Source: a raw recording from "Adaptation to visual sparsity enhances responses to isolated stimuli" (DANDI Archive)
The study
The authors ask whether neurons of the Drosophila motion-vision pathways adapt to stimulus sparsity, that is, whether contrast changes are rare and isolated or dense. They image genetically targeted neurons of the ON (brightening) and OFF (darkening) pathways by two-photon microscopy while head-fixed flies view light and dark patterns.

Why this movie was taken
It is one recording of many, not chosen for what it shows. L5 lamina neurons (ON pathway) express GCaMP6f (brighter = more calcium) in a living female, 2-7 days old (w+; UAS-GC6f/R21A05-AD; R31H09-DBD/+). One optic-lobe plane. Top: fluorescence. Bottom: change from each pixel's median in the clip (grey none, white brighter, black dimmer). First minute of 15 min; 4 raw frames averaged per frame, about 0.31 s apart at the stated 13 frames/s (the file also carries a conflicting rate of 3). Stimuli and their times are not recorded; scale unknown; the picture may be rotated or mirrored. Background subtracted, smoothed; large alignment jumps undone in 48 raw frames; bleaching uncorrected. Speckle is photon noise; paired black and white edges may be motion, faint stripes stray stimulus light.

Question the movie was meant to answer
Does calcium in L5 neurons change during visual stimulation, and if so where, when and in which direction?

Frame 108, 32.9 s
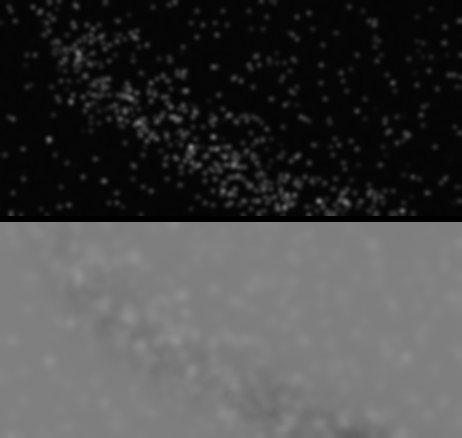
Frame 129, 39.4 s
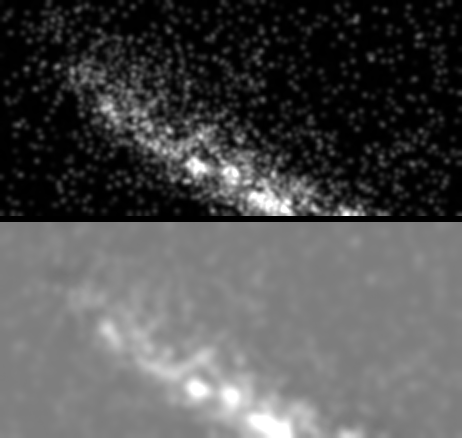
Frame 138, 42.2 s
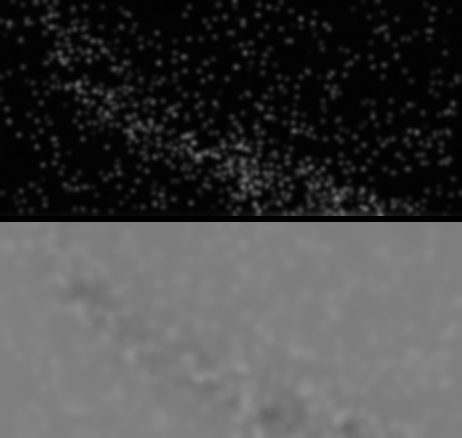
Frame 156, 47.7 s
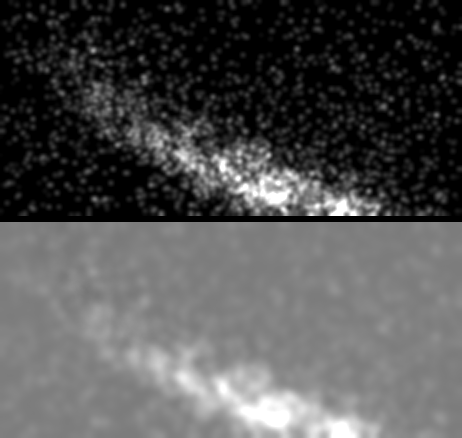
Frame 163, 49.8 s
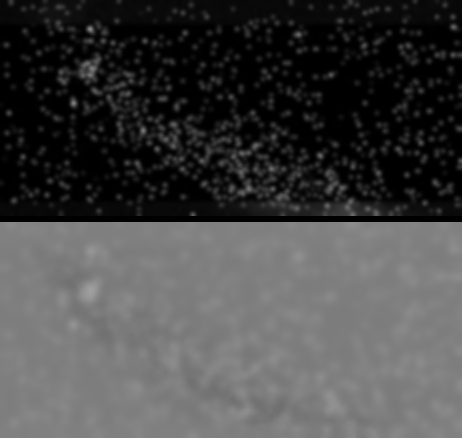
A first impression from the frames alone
Each travelling calcium wave is preceded by a rise shared by all columns, and the delay depends on wave direction. Notes and frames: shared rises at about 25.5, 38, 46.5 and 53.5 s precede waves at about 27.7, 39.4, 47.7 and 56.0 s. The delay is about 2.2-2.5 s for the two upper-to-lower waves but about 1.2-1.4 s for the two lower-to-upper waves. Inference: the shared rise may mark stimulus onset, and the wave the later crossing of each column's receptive field by an edge or bar; receptive fields off the centre of the path would make the delays unequal. If the edge was still outside these receptive fields at onset, L5 would carry a wide-field onset signal besides its columnar one. A simple alternative is a uniform change to an intermediate luminance before each edge, which would drive every column locally. Only two examples per direction were seen.

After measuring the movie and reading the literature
Shared calcium rise near stimulus start, before sweep
In two flies, most of a row of visual neurons brightened together shortly before each of four calcium waves crossed it, and the longer wait for waves going one way is probably because something bright travelled the same off-centre path back and forth, although the stimulus itself was not recorded.

L5 neurons repeat once per column of the fly's eye map, so an object crossing the screen should light up their terminals as a travelling wave. The first reader saw a rise along the row before each of four waves, and a wait that depends on wave direction.

What could not be tested comes first. No stimulus record exists, light inside the receptive fields is unknown, and only one minute in two flies could be compared. The cause is therefore inferred.

What is seen is solid. The early rise occurs in 4 of 4 episodes in each of two flies, and in 91 of 96 bin-episodes. It is 2.2-7.3 times the dark level against a noise of 0.07-0.11. 'All columns' and 'together' are both slightly too strong: four of five misses lie in one end bin, and onset along the row can spread by up to 2 s. The wait is longer one way in 4 of 4 pairs: 2.95 and 3.08 s against 2.18 and 2.19 s; in the second fly 2.87 and 2.48 s against 1.73 and 1.95 s.

Stray light gives a rough stimulus clock. Its profile in the second sweep of each pair resembles the first reversed, in 4 of 4 pairs. A bright object going and returning along one path explains this, and makes the wait depend on where the columns look. Predicting waits this way misses by at most 0.59 s in 24 tests, 17 within one frame; assuming equal waits misses by 0.30-1.64 s.

Several measurements weaken this. Fluorescence leaks into the clock. In the main fly the reversal survives a correction slightly above the bound set by the data, but delay predictions become threshold-dependent, and a larger correction removes it. In the second fly the leak is poorly bounded and calcium itself is mirror-like, so that fly is not independent support. In episode 3 calcium rises 0.4-0.5 s before detectable light in both flies.

Calcium is higher in rising than in falling light of similar level in 6 of 6 comparisons, with overlapping ranges in 5. An adapting ON response fits, whether driven by scattered light, described for fly displays, or by a wide-field circuit.

Processing is unlikely to create the rise. One plane is shown, without projection; averaging four frames limits timing to 0.31 s; smoothing acts within frames; image shifts are no larger than in dark gaps. One-minute excerpts do limit repeats to two per direction.

The nearest opened paper, PMC13211874, used flashes, edges and bars on other cells. What remains new is only this description in L5. The source abstract does not report it; the paper was unavailable.

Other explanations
1. Uniform intermediate luminance before each sweep, the first reader's simple alternative. Test needed: screen record. Against: light ramps, and raw profiles are mirror-like (4 of 4 pairs, leak caveat above). Not excluded for a weak step; episode 3's early calcium would suit one. About 0.15.

2. Optical scatter or screen reflection reaching every receptive field. Test needed: luminance at the eye; cannot be run. For: such effects are described for fly displays. At matched light, median calcium is higher while light rises than while it falls in 6 of 6 comparisons (3 light bands x 2 flies; e.g. main 5.16, n=9 frames, against 1.43, n=5), but ranges overlap in 5 of 6 and calcium leak into L and response history confound this. This suits an adapting ON response but does not separate rivals 2 and 3.

3. Wide-field neural input to L5. Test needed: distant stimulus with local luminance constant; cannot be run. About 0.2.

4. True direction preference of L5. Unneeded if the geometry holds, but with one path pair of each kind and no record it is not formally excluded. About 0.05.

5. Motion, focus or stray light faking the rise. Image shift during rises is within 2 half-scale px, no more than in dark gaps; off-tissue mean at rises is about 1 raw unit. About 0.03.

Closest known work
Nearest: PMC13211874 (passages read). Same: moving edges, 5-degree bars and full-field flashes shown to fly visual neurons; C2 and C3 synapse onto L5. Differs: records C2, C3, Mi1 and T4/T5, not L5, in the passages read, and no shared rise before a wave. Left as new: only the description of this pattern in L5, in two flies.

PMC10256145 (passages read): dynamic surround suppresses medulla responses; an annulus keeps surround stimuli out of the receptive field. Same spill-over concern; different cells, opposite effect.

PMC11025907 (passages read): light bleeding and scatter in fly displays; supplies the optical rival. Not shown to be this set-up.

PMC8371135 (passages read): ON bars on a dark background map Tm9 receptive fields; no onset-delay result seen.

PMC8967382 (passages read): L1-L3 responses to flashes, and L1 to moving ON edges; behavioural tests used dark intervals. Not L5.

PMC6823504 (passages read): subtracts mild bleed-through of a panoramic stimulus; here such light is used as a clock.

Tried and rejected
- My earlier statement that geometry predicts every delay within one frame: too strong; 17 of 24 across thresholds, and it fails at some thresholds after leak correction.
- My earlier statement that falling light leaves almost no calcium: too strong; medians differ in 6 of 6 but ranges overlap in 5 of 6.
- Second fly's mirror symmetry as independent evidence: dropped, because its calcium is equally mirror-like.
- Image motion as the cause.
- Later L5, Mi1, Tm1, T4/T5 movies as replicates: different sequences.

